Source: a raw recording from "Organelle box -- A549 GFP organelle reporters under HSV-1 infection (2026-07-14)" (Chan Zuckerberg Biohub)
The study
Live A549 human lung adenocarcinoma cells, each well carrying one GFP-tagged organelle marker, were left uninfected or given mCherry-tagged herpes simplex virus 1 (HSV-1) at MOI 3 and imaged on a spinning-disk confocal.

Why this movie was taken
It is one of 32 infected fields (wells C3, D3) for this marker; 18 uninfected fields (A3, B3) are controls. The set records an organelle marker, cell shape, virus signal and nuclei together; this field was not chosen for its content. Top left: GFP, labelled ATG101 (autophagosome formation sites), but the name is doubtful: the pattern matches EDC4 (P-bodies) on other plates, so lines may have been swapped. Top right: label-free phase, one plane. Bottom left: viral mCherry, which fills infected cells, one plane. Bottom right: Hoechst (DNA), one plane. Seven frames, at 0, 3, 6, 9, 12, 15 and 18 h after virus was added; 0.351 µm per pixel. GFP is a maximum projection that may not span the full cell depth. Fluorescence has gamma 0.7 and fixed contrast, and bright parts can saturate. Bleaching, drift and focus are uncorrected. Cells can move, divide or detach unseen between frames.

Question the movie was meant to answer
None is stated for this field; in general, do the GFP pattern, cell shape, mCherry signal and nuclei change over 18 h after virus addition, and if so when and in which cells?

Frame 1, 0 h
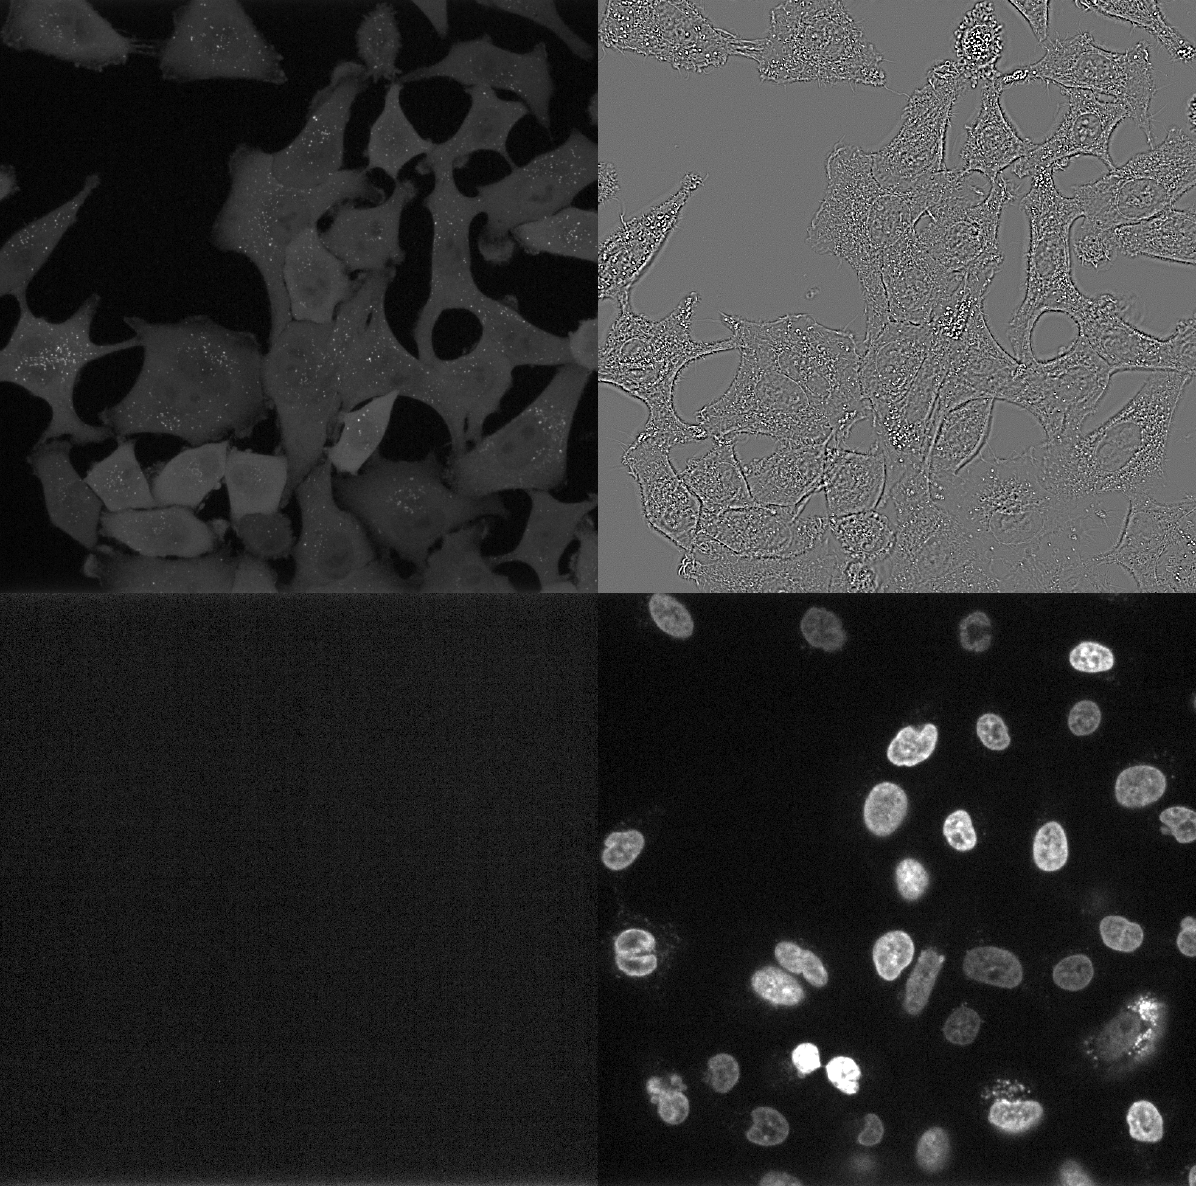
The system is a patchy sheet of A549 lung epithelial tumour cells meeting HSV-1. In other work, the virus fuses with the host cell, its capsids travel along microtubules to nuclear pores, and viral DNA is transcribed and copied in the nucleus, while viral factors shut down host mRNA and protein synthesis. The experiment asks how a GFP-tagged compartment responds. If the tag is ATG101, puncta would mark sites where autophagosomes start; if it is EDC4, they would mark P-bodies, condensates of mRNA-decapping machinery. Discrete dots over a diffuse cytoplasmic pool fit either, so this frame cannot settle the identity.

The cells are at baseline. They lie flat and well attached, joined by contacts and thin processes around open gaps, and only an occasional cell is rounded. Puncta number varies widely between cells: some hold dozens, while several small, brighter cells hold mostly diffuse protein. Most nuclei are oval or lobed with textured chromatin. One pair is small and intensely stained, perhaps recently divided sisters, and two cells carry Hoechst-positive granules outside the nucleus, possibly dye in lysosomes. No cell shows mCherry above background, as expected before viral genes are expressed; this does not exclude bound or entering virions, which are probably too dim to detect here.

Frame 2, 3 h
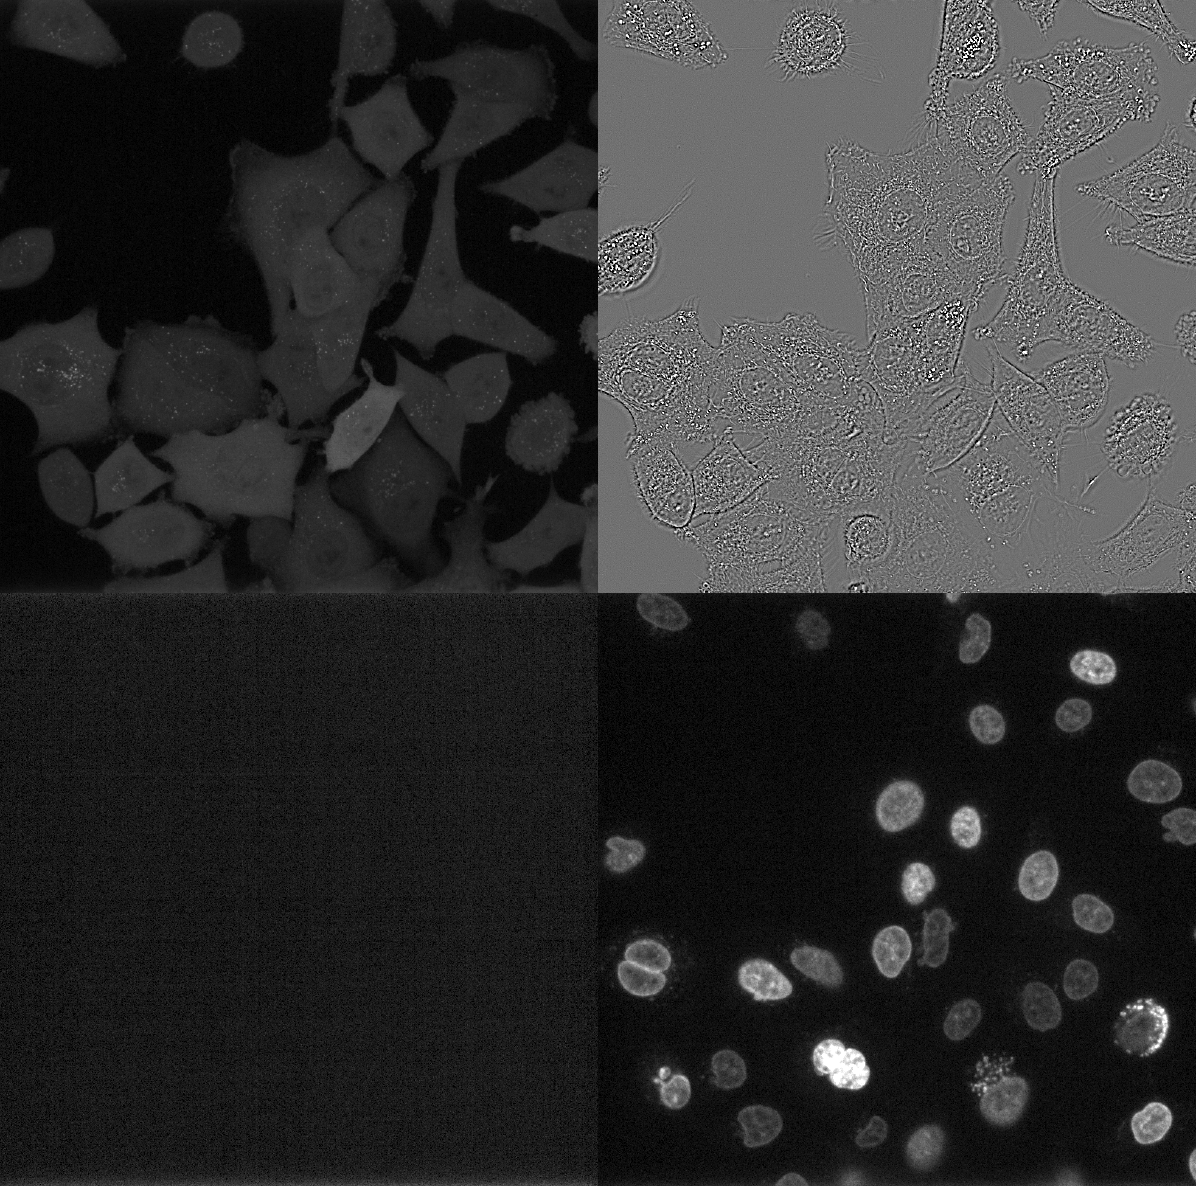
Cells are letting go of the substrate and of each other, before any mCherry rises above background. One upper cell has become a ball ringed by retraction fibres, the granule-laden cell at the lower right has rounded, and one at the left edge has contracted to a body with a thin tail. The two whose nuclei are clear keep interphase chromatin, so mitosis is unlikely. The area covered by cells falls from about 60% to 53% of the field, whereas three uninfected fields from this set gain cover over the same interval. Early virus-driven loss of adhesion is therefore likelier than a general effect of imaging, although a response to the inoculum itself remains possible.

GFP puncta fall to roughly a third in number across the field but persist in the binucleate cell at the left and its large neighbour. Puncta also drop by about half in two uninfected fields from one control well, so this early loss need not be viral; bleaching, focus or recovery from handling could contribute. Nuclei also stain more weakly overall, which alone does not show chromatin remodelling.

The two intensely stained nuclei, pointed toward each other at 0 h, now touch inside what looks like one broad cell. Sisters probably rejoined after failed cytokinesis, though cell fusion is possible.

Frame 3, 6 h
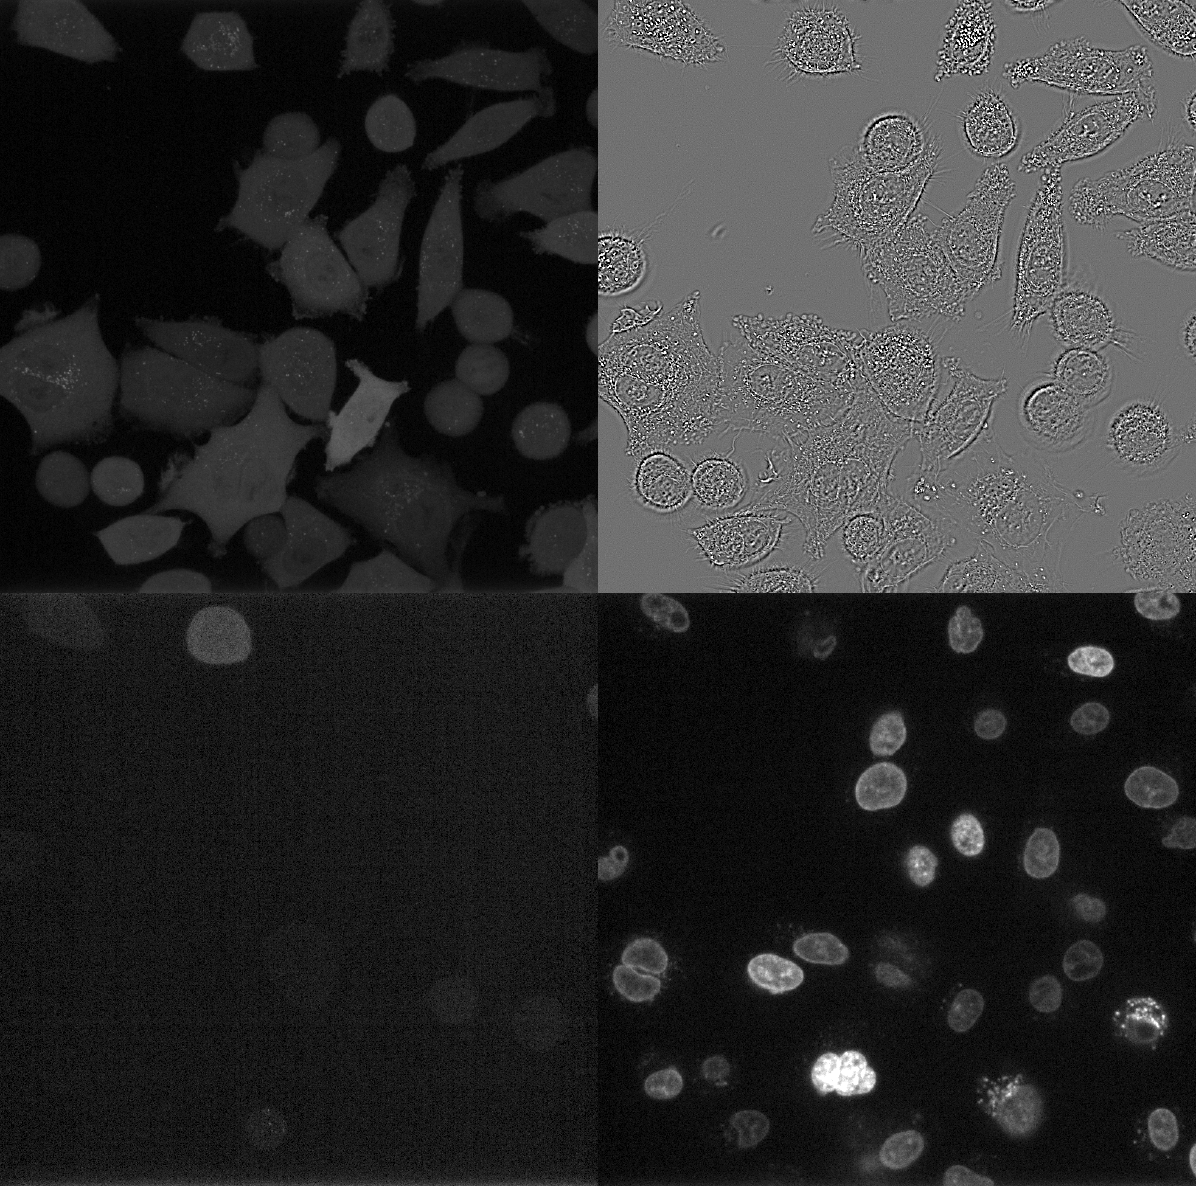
Viral gene expression has become visible, unevenly. The upper cell that balled up by 3 h is now clearly filled with mCherry, its upper-left neighbour shows a weaker rise, and a few rounded cells are barely above background. At MOI 3, differences in virus dose and entry time could produce this spread. The brightest cell also has a flatter, angular outline and clearer GFP puncta, so early viral expression does not require their loss.

Detachment has spread well beyond cells with obvious mCherry: a ball now sits at the upper-left shoulder of the central sheet, and others round up at the right and lower left. Cells cover only about 44% of the field, down from 60% at 0 h, while uninfected fields have kept spreading. This makes viral effects below mCherry detection the likelier cause, with a reaction to the inoculum still possible. Rounded cells show mostly diffuse GFP, but the limited projection depth may hide puncta.

The weakly positive upper-left cell and the faint left-edge cell now have dark voids in their Hoechst-stained nuclei. Viral replication compartments displacing host chromatin are a plausible cause; nucleoli or focus remain alternatives. The intensely stained nuclei remain clustered in one broad cell, without detectable mCherry.

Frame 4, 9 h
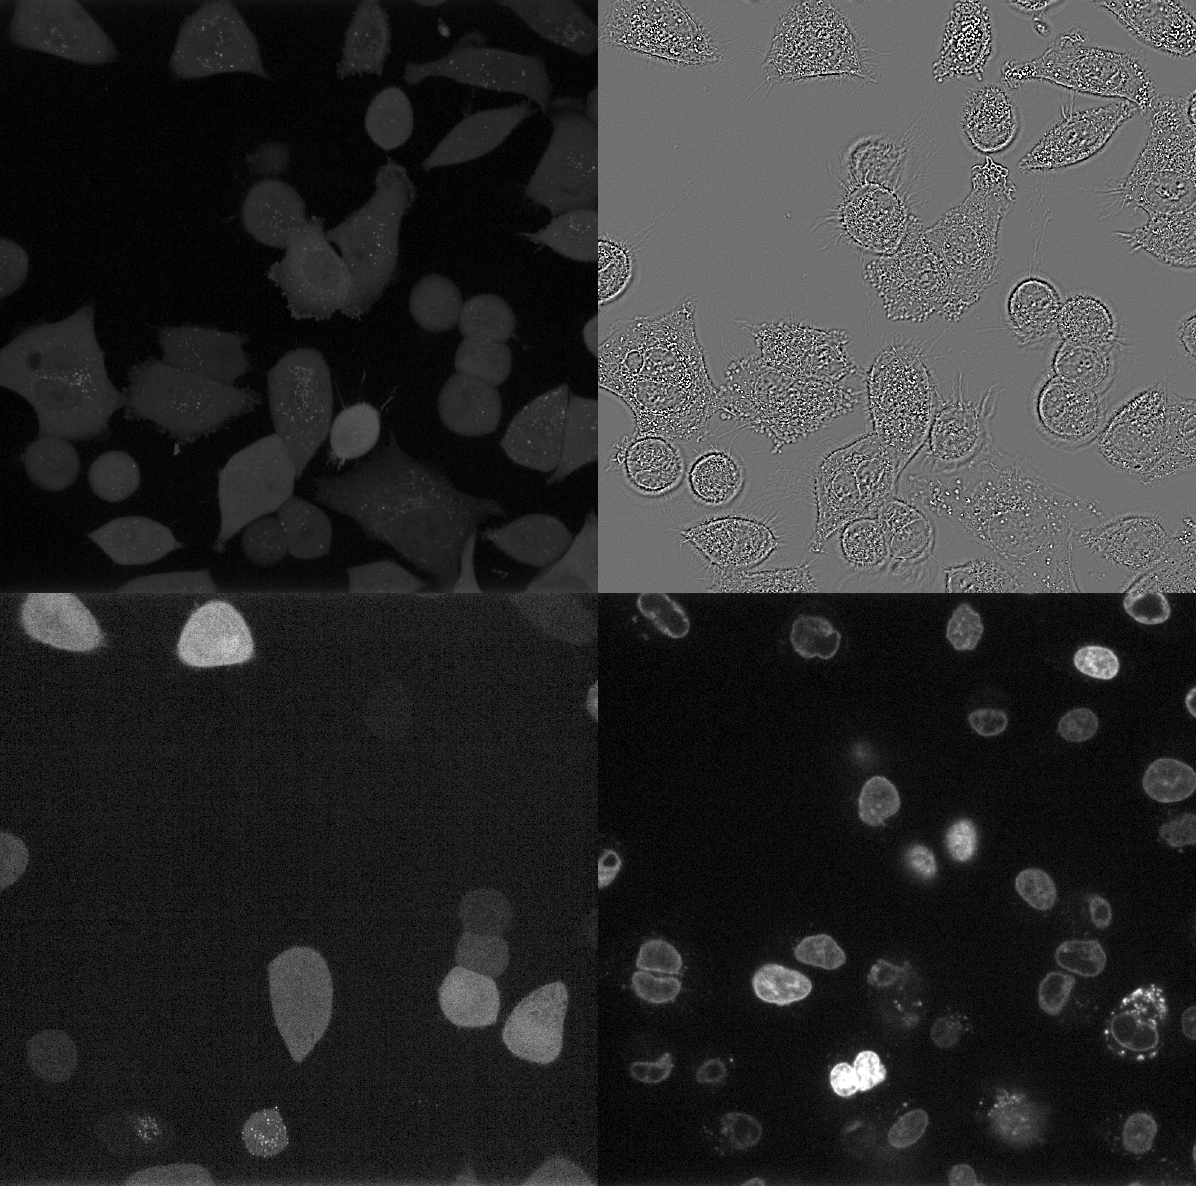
Viral gene expression is spreading through the culture as more cells reach its detectable phase. The two upper positive cells brighten strongly, while the central teardrop-shaped cell, several rounded cells at the right and the granule-laden cell now clearly contain mCherry. This staggered rise fits unequal dose or entry time; some later-positive cells may be secondary infections.

Rounding is partly reversible: the granule-laden cell has re-spread and the upper cell has broadened as mCherry rose, so these cells have regained adhesion and are not simply dying. Meanwhile, several cells without clear mCherry round up, including the large central one.

The granule-laden, upper and upper-left nuclei have dark interiors with Hoechst-stained rims, strengthening the case for viral replication compartments pushing chromatin outward. GFP puncta are distinct in the granule-laden and upper cells. In the teardrop cell, GFP is instead partly arranged in a thread-like network close to the nucleus, with separate dots elsewhere. Infection therefore has not abolished the labelled structures but may be rearranging them; shape-dependent sampling or reversible disassembly could explain their scarcity in rounded cells.

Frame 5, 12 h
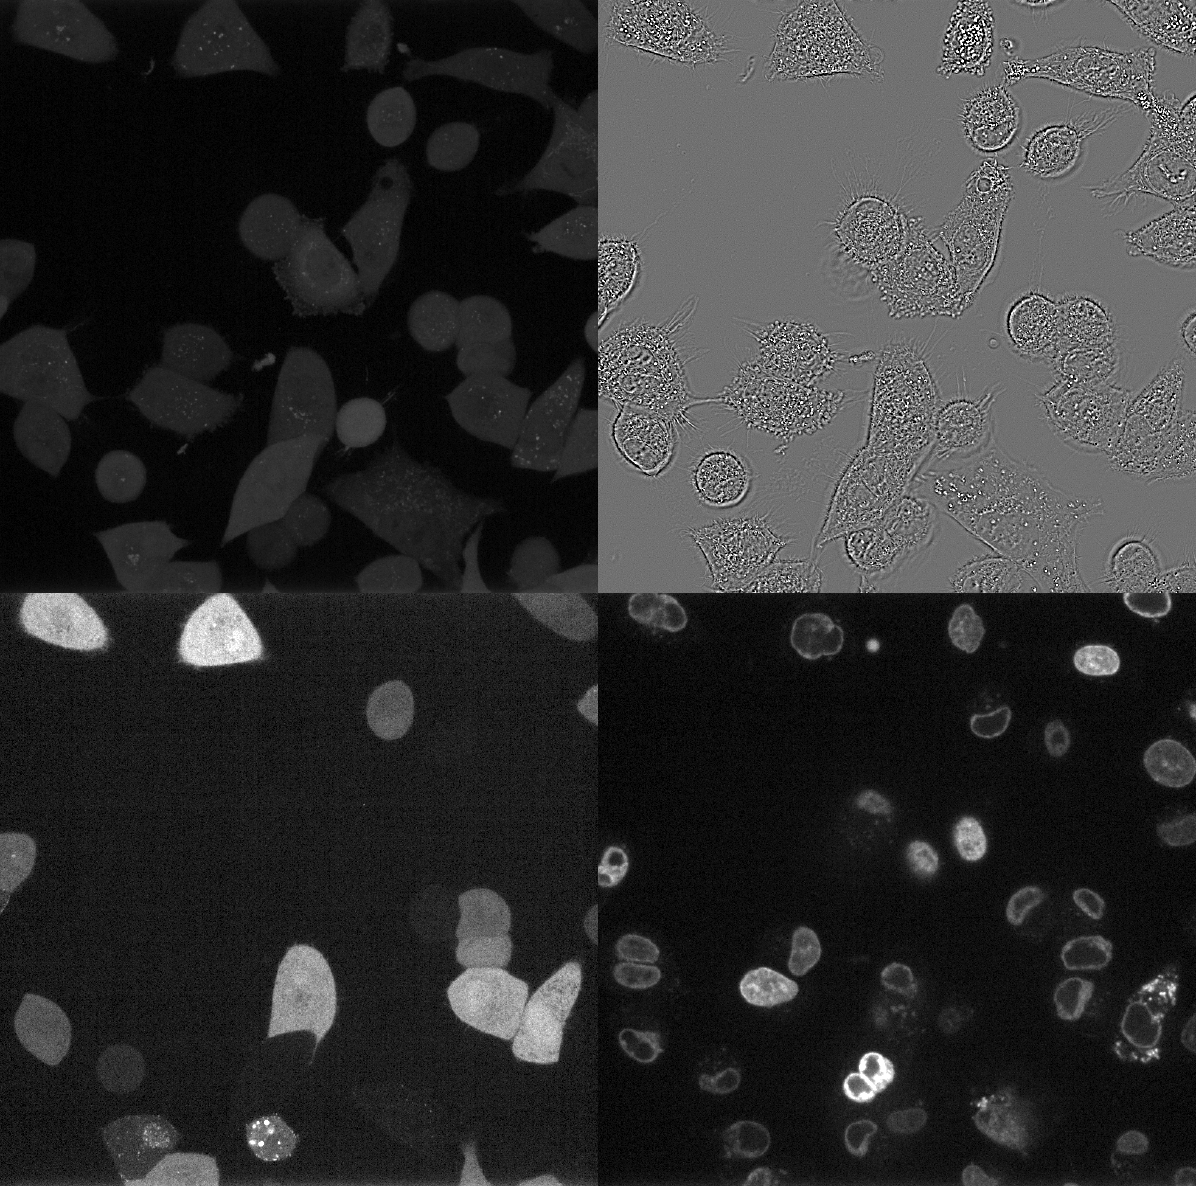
The infected cells appear to pass through staggered stages: rounding, nuclear remodelling, rising viral expression, then partial re-spreading. The lowest cell in the right-hand chain flattens into a polygon and shows clear GFP puncta as mCherry rises, and the rounded lower-left cell also stretches out. Meanwhile, the upper-right spindle cell balls up with a small, dark-centred nucleus but almost no mCherry. This favours virus-driven rounding over handling stress, as does the uninfected culture, which stays flat and by this time covers 85–95% of the three fields examined, against 35% here.

Chromatin is now pushed into rims or crescents in many cells, including the newly mCherry-positive upper rounded cell. Even the intensely stained paired nuclei have hollowed while their shared cell is barely above mCherry background, so viral replication compartments may expand before the reporter is obvious. In other work, compartment growth and displacement of chromatin to the nuclear edge proceed together (PMC6832731).

In several bright cells, mCherry is modestly stronger over the nucleus, most clearly in the granule-laden cell, possibly reflecting nuclear accumulation. One lower cell's mCherry granules have enlarged; viral assemblies or lysosomal accumulation are possible. The upper cell's GFP puncta look fewer and larger, perhaps through coalescence, though focus could contribute.

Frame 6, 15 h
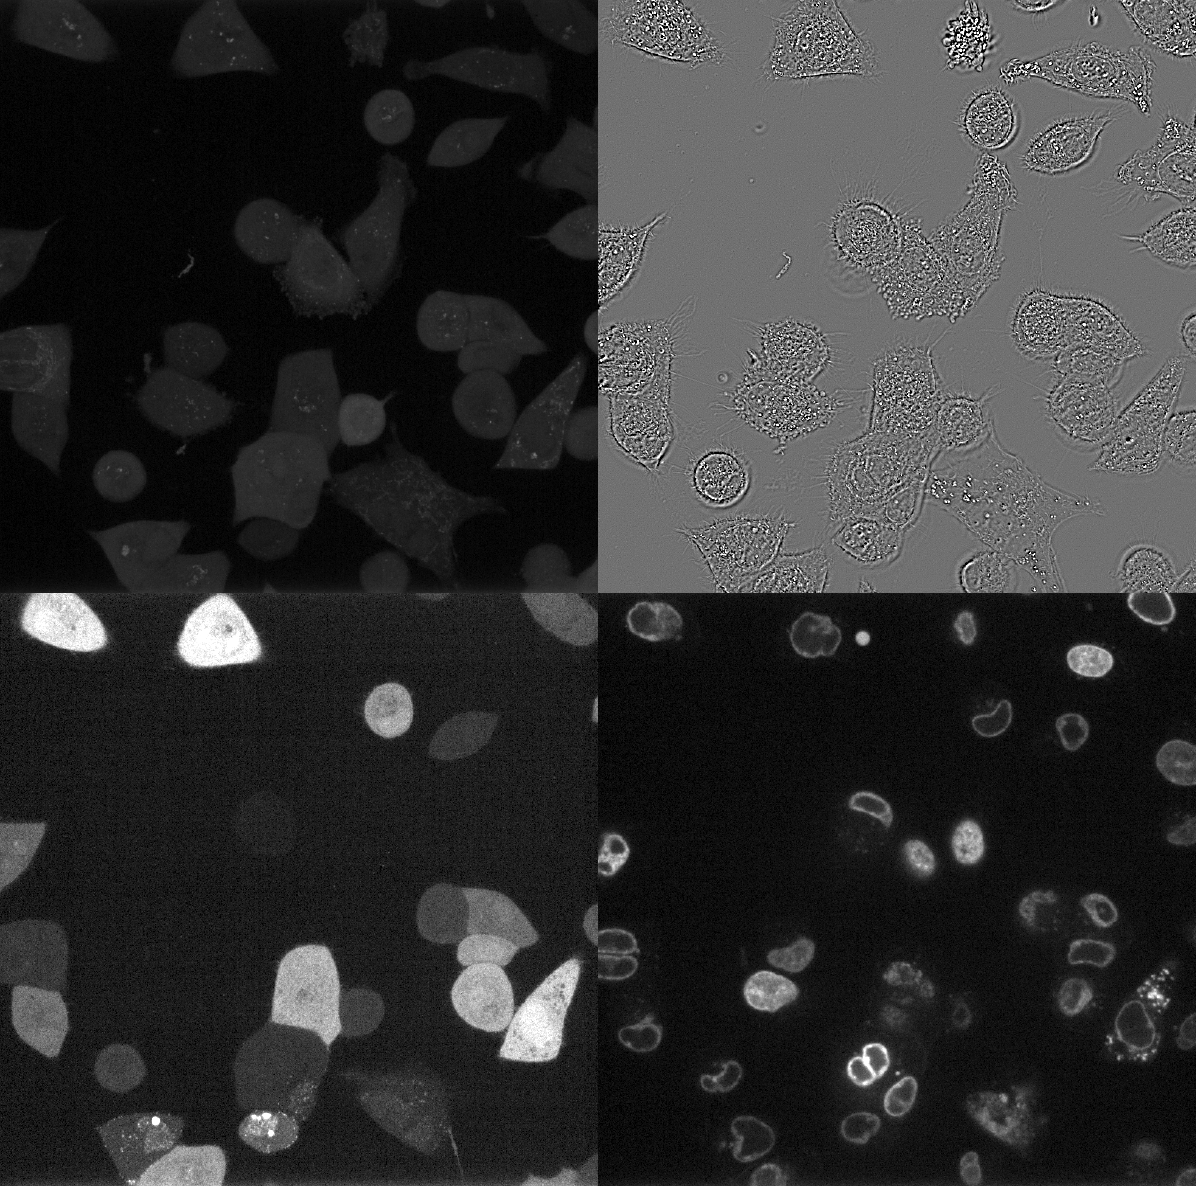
Infection is moving through the expected sequence in the late-starting cells. The upper-right spindle cell, rounded with a dark-centred nucleus and almost no mCherry at 12 h, has re-spread and now makes the reporter. The broad cell holding the hollowed paired nuclei has also become clearly positive, supporting the idea that nuclear remodelling can precede obvious mCherry. A third rimmed nucleus now lies within its outline, where the dimmer neighbour stood as a separate ball at 12 h, so fusion is possible, but overlap is too. The round cell left of the central sheet now has a chromatin rim and barely detectable mCherry.

Re-spreading is not a stable endpoint: the polygonal cell in the right-hand chain has rounded again while still bright. The mCherry-negative top cell has shrunk into a blebbed mass with a smaller nucleus, probably dying; infection below detection or unrelated stress could be responsible.

GFP is being reorganised as well as redistributed. The left binucleate cell turns positive with fine GFP threads wrapped around its nuclei, and the large lower-right cell carries a thread-like GFP network. Uninfected fields show separate dots instead, so the change goes with exposure to virus, though which membranes or condensates form it is unknown. Two central cells remain flat, textured and mCherry-negative, perhaps uninfected or delayed.

